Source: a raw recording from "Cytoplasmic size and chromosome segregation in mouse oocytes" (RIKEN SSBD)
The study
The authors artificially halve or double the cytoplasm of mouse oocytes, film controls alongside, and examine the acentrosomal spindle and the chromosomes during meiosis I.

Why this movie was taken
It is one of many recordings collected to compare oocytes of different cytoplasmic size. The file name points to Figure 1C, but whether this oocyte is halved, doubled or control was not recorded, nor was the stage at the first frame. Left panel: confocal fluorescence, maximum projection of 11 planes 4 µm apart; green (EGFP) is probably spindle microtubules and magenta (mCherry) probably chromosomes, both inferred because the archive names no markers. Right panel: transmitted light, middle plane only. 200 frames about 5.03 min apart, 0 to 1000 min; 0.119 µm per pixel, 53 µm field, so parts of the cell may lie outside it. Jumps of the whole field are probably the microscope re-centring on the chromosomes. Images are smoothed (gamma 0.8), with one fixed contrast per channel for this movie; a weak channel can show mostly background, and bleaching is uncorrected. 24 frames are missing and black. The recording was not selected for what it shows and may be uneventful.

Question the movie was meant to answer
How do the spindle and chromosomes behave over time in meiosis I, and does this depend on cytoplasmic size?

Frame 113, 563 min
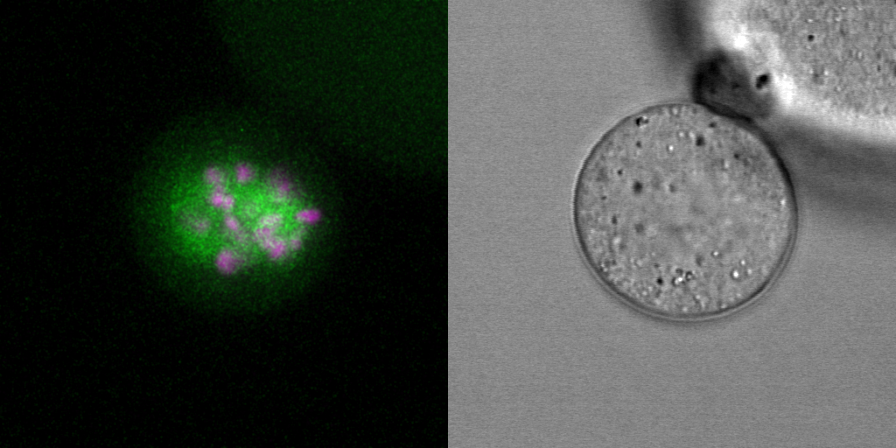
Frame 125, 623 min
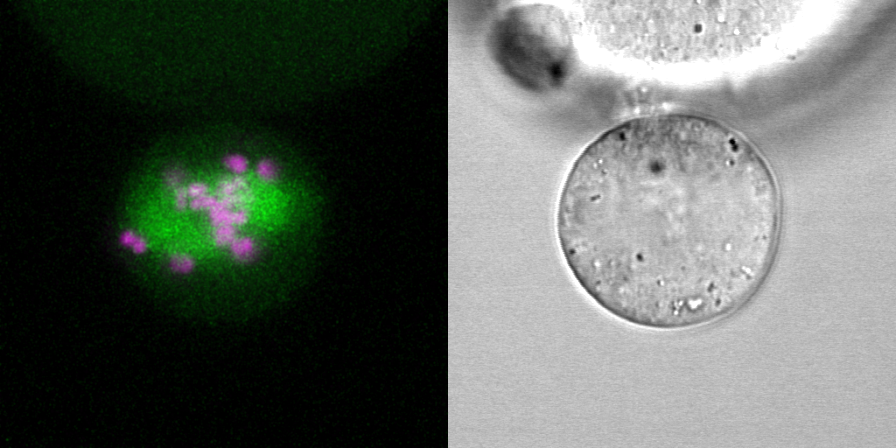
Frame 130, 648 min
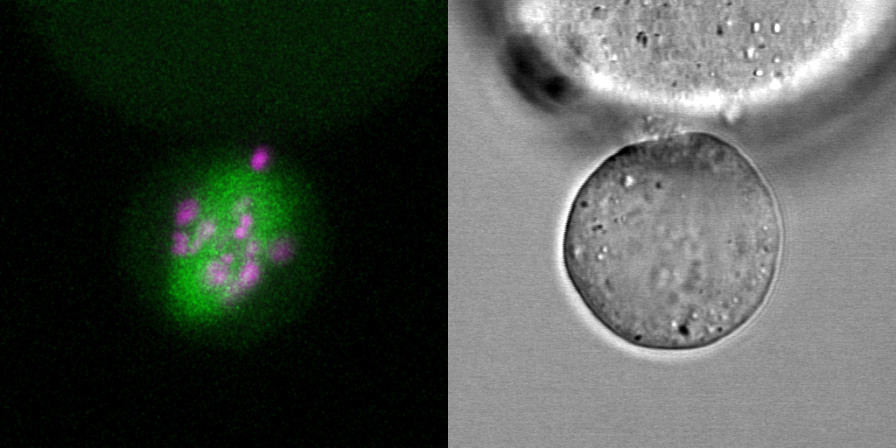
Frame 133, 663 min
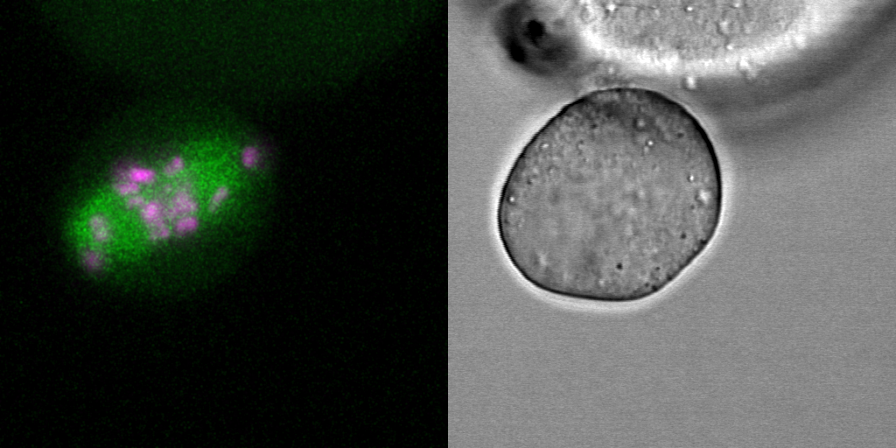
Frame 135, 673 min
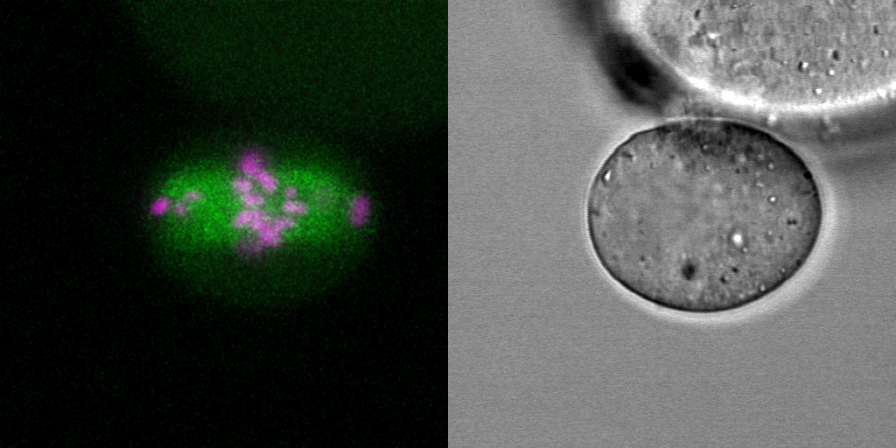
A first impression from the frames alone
A first polar body builds a bipolar spindle and holds a metaphase-like plate for hours. Seen: the polar body's chromosomes stay condensed, scatter on a new microtubule mass, gather at the equator by 663–693 min and remain undivided at 1000 min. Known: mouse first polar bodies often degenerate or keep a disordered spindle, and eggs arrest at metaphase II through Emi2. Inference: this polar body of about 26 µm, perhaps a tenth of the oocyte's volume, may have inherited enough cytoplasm to sustain an egg-like arrest. A checkpoint held by the stranded polar chromosomes could look the same. In two 70 µm oocytes of the dataset the polar bodies showed no such tidy plate in the frames examined.

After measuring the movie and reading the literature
Discarded polar body holds metaphase for five hours
In one of three mouse polar bodies that could be seen late, the small discarded cell built a two-ended spindle, lined up about four fifths of its chromosomes and stayed undivided for five hours, with about two chromosomes' worth stuck at each end.

The decisive tests of cause cannot be run here: the archive has no cyclin B, Emi2 or checkpoint reporter and no drug treatment. What can be said rests on one polar body, out of three that could be seen late.

After meiosis I the mouse oocyte rebuilds a spindle at once and waits at metaphase II. Its sister, the first polar body, is usually treated as debris. In this movie it did something similar. After abscission (about frame 101) its chromosomes stayed condensed and wandered on a changing microtubule mass for over two hours. Between 663 and 693 min a straight bipolar spindle formed, lengthening from about 19 to 30 µm, and a plate appeared and lasted to the end, at least 307 min. The densest 5 µm rose from 0.54 to 0.78 of the chromatin, matching the oocyte's MI plate at 0.71. The measure that fell to zero at anaphase I shows no such fall here.

The plate is incomplete, which the first reader did not report. About 9 and 10 % of chromatin stays at the two poles, roughly two dyads each if there are twenty. Off-plate chromosomes are present before the plate forms, so failed congression is likelier than partial anaphase. The spindle outgrows the 25.4 µm cell, which stretches to about 35 by 21 µm. Length and outline correlate (0.90 overall, 0.36 for frame-to-frame changes). That fits pushing by the spindle, but a cortex protruding near chromosomes would fit too.

A sustained M-phase-like state is likely in this cell. Emi2-type arrest, a checkpoint kept on by the stranded chromosomes, and failing cytoplasm all remain possible. Measurements that go against a perfectly steady arrest: the spindle dims from 126 to 98 before recovering, and shortens late.

The size link is not supported. The polar body has 10-12 % of the oocyte's volume. Neither late comparison has a tidy plate, but both are squeezed. L44 keeps condensed chromosomes on a bent array with 0.47 in the densest 5 µm. L8 scores 0.60, but in off-centre clumps, and it was out of view for hours, so division or death is not excluded. L43 is lost too early.

Projection is unlikely to fake a narrow band on a long axis, but it can hide chromosomes and makes lengths minimum values.

The abstract, all that was readable of the source, concerns meiosis I. The nearest opened paper says first polar bodies sometimes divide and that their genomes can be used after transfer. What is left is a single live case of a held, incomplete plate. Scoring polar bodies by volume and compression across the archive is the next step.

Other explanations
1. Checkpoint hold by the stranded chromosomes (about 30 % as main brake). For: about 19 % of chromatin stays at the poles for the whole hold. Against: an egg would arrest at metaphase II anyway. No Mad2 or tension marker.

2. Passive failure of a dying cell (about 25 %). For: L8's chromatin becomes rounded clumps; L21's plate barely changes; its spindle shortens late. Against: in L21 the outline and spindle keep changing, and chromosomes do not collapse into balls by frame 200.

3. Partial anaphase II with separated chromatids at the poles (about 7 %). For: near-equal mass at the two poles, appearing while the spindle lengthens. Against: off-plate chromosomes are present at frames 129-131, before the plate forms; the plate fraction is then flat.

4. Compression rather than volume makes the other PBs untidy (about 60 % for the difference between movies). For: both untidy PBs are squeezed, 2 of 2. Against: only one uncompressed PB was testable late.

5. Microtubule marker over-stabilises the spindle (about 25 % contribution; marker not named; the laboratory later used EGFP-Map4). For: long dense spindle in a small cell. Against: the oocyte's MI spindle, about 25 µm, divided normally.

6. Projection, averaging or excerpting (under 5 %). Maximum projection overlays depths, but a band that is narrow along a 27-31 µm axis would need strong tilt to be false, and tilt would make the spindle look short. The stack spans about 40 µm, more than the 25 µm PB. Projection can hide some pole or off-plate chromosomes and makes lengths minimum values, so late shortening could partly be tilt. Nothing was averaged in time; 24 black frames leave gaps, none long enough to hide an anaphase and its reversal.

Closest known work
Nearest opened: PMC12294821, a review. It states that the first polar body sometimes divides in two and that polar body transfer in mice gave normal progression. Same: first polar body chromosomes stay usable. Differs: no spindle filmed inside the polar body. What is left as new: a live record, in 1 polar body, of an incomplete plate held at least 307 min on a spindle longer than the cell's original diameter.

PMC6168559 (opened): large polar bodies after altered spindle migration or Mos depletion, with live spindles; cites Elbaz 2010 on oocytes with two metaphase II spindles. Differs: no plate held inside a polar body in the passages read.

PMC8962687 (opened): large polar body defined as over 1/3 of oocyte diameter, 21.67 % in controls; L21 (0.46-0.49) and L43 (about 0.38) would count. Differs: no polar body spindle in passages read.

PMC3179692 (opened): calls polar bodies 'designed for apoptosis'.

PMC7253481 (opened): same laboratory; MII cytoplasm supports spindle bipolarisation. Oocyte, not polar body.

PMC3220673 (abstract only): a single bivalent inhibits cyclin B1 degradation in mouse MI; supports the checkpoint rival.

From memory, not tested: Mos-null first polar bodies divide; older electron microscopy describes polar body spindles.

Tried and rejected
Rejected: a complete plate (about 19 % of chromatin is at the poles); slow anaphase in the PB (plate fraction flat); constant spindle brightness (falls from 126 to 98, returns to 116).

Withdrawn from my first version: that L8 repeats 'undivided' chromatin. Its densest 5 µm holds 0.60±0.03 but off-centre (0.70 of spindle length), with separate clumps, and the PB is out of view between about frames 119 and 187.

Replaced: straight-axis mid-zone scores for bent spindles by a curved-axis score, which raised L8 from 0.05-0.10 to 0.60. So this score alone does not prove a plate; central position and shape are also needed. L44's 17 of 58 frames touching the image edge were excluded.

L43: passes through a band at frame 150, scatters at 153, then is lost. Its frame 158-160 spindle masks failed (45 µm) and were ignored. Ten searches gave no paper describing this event.

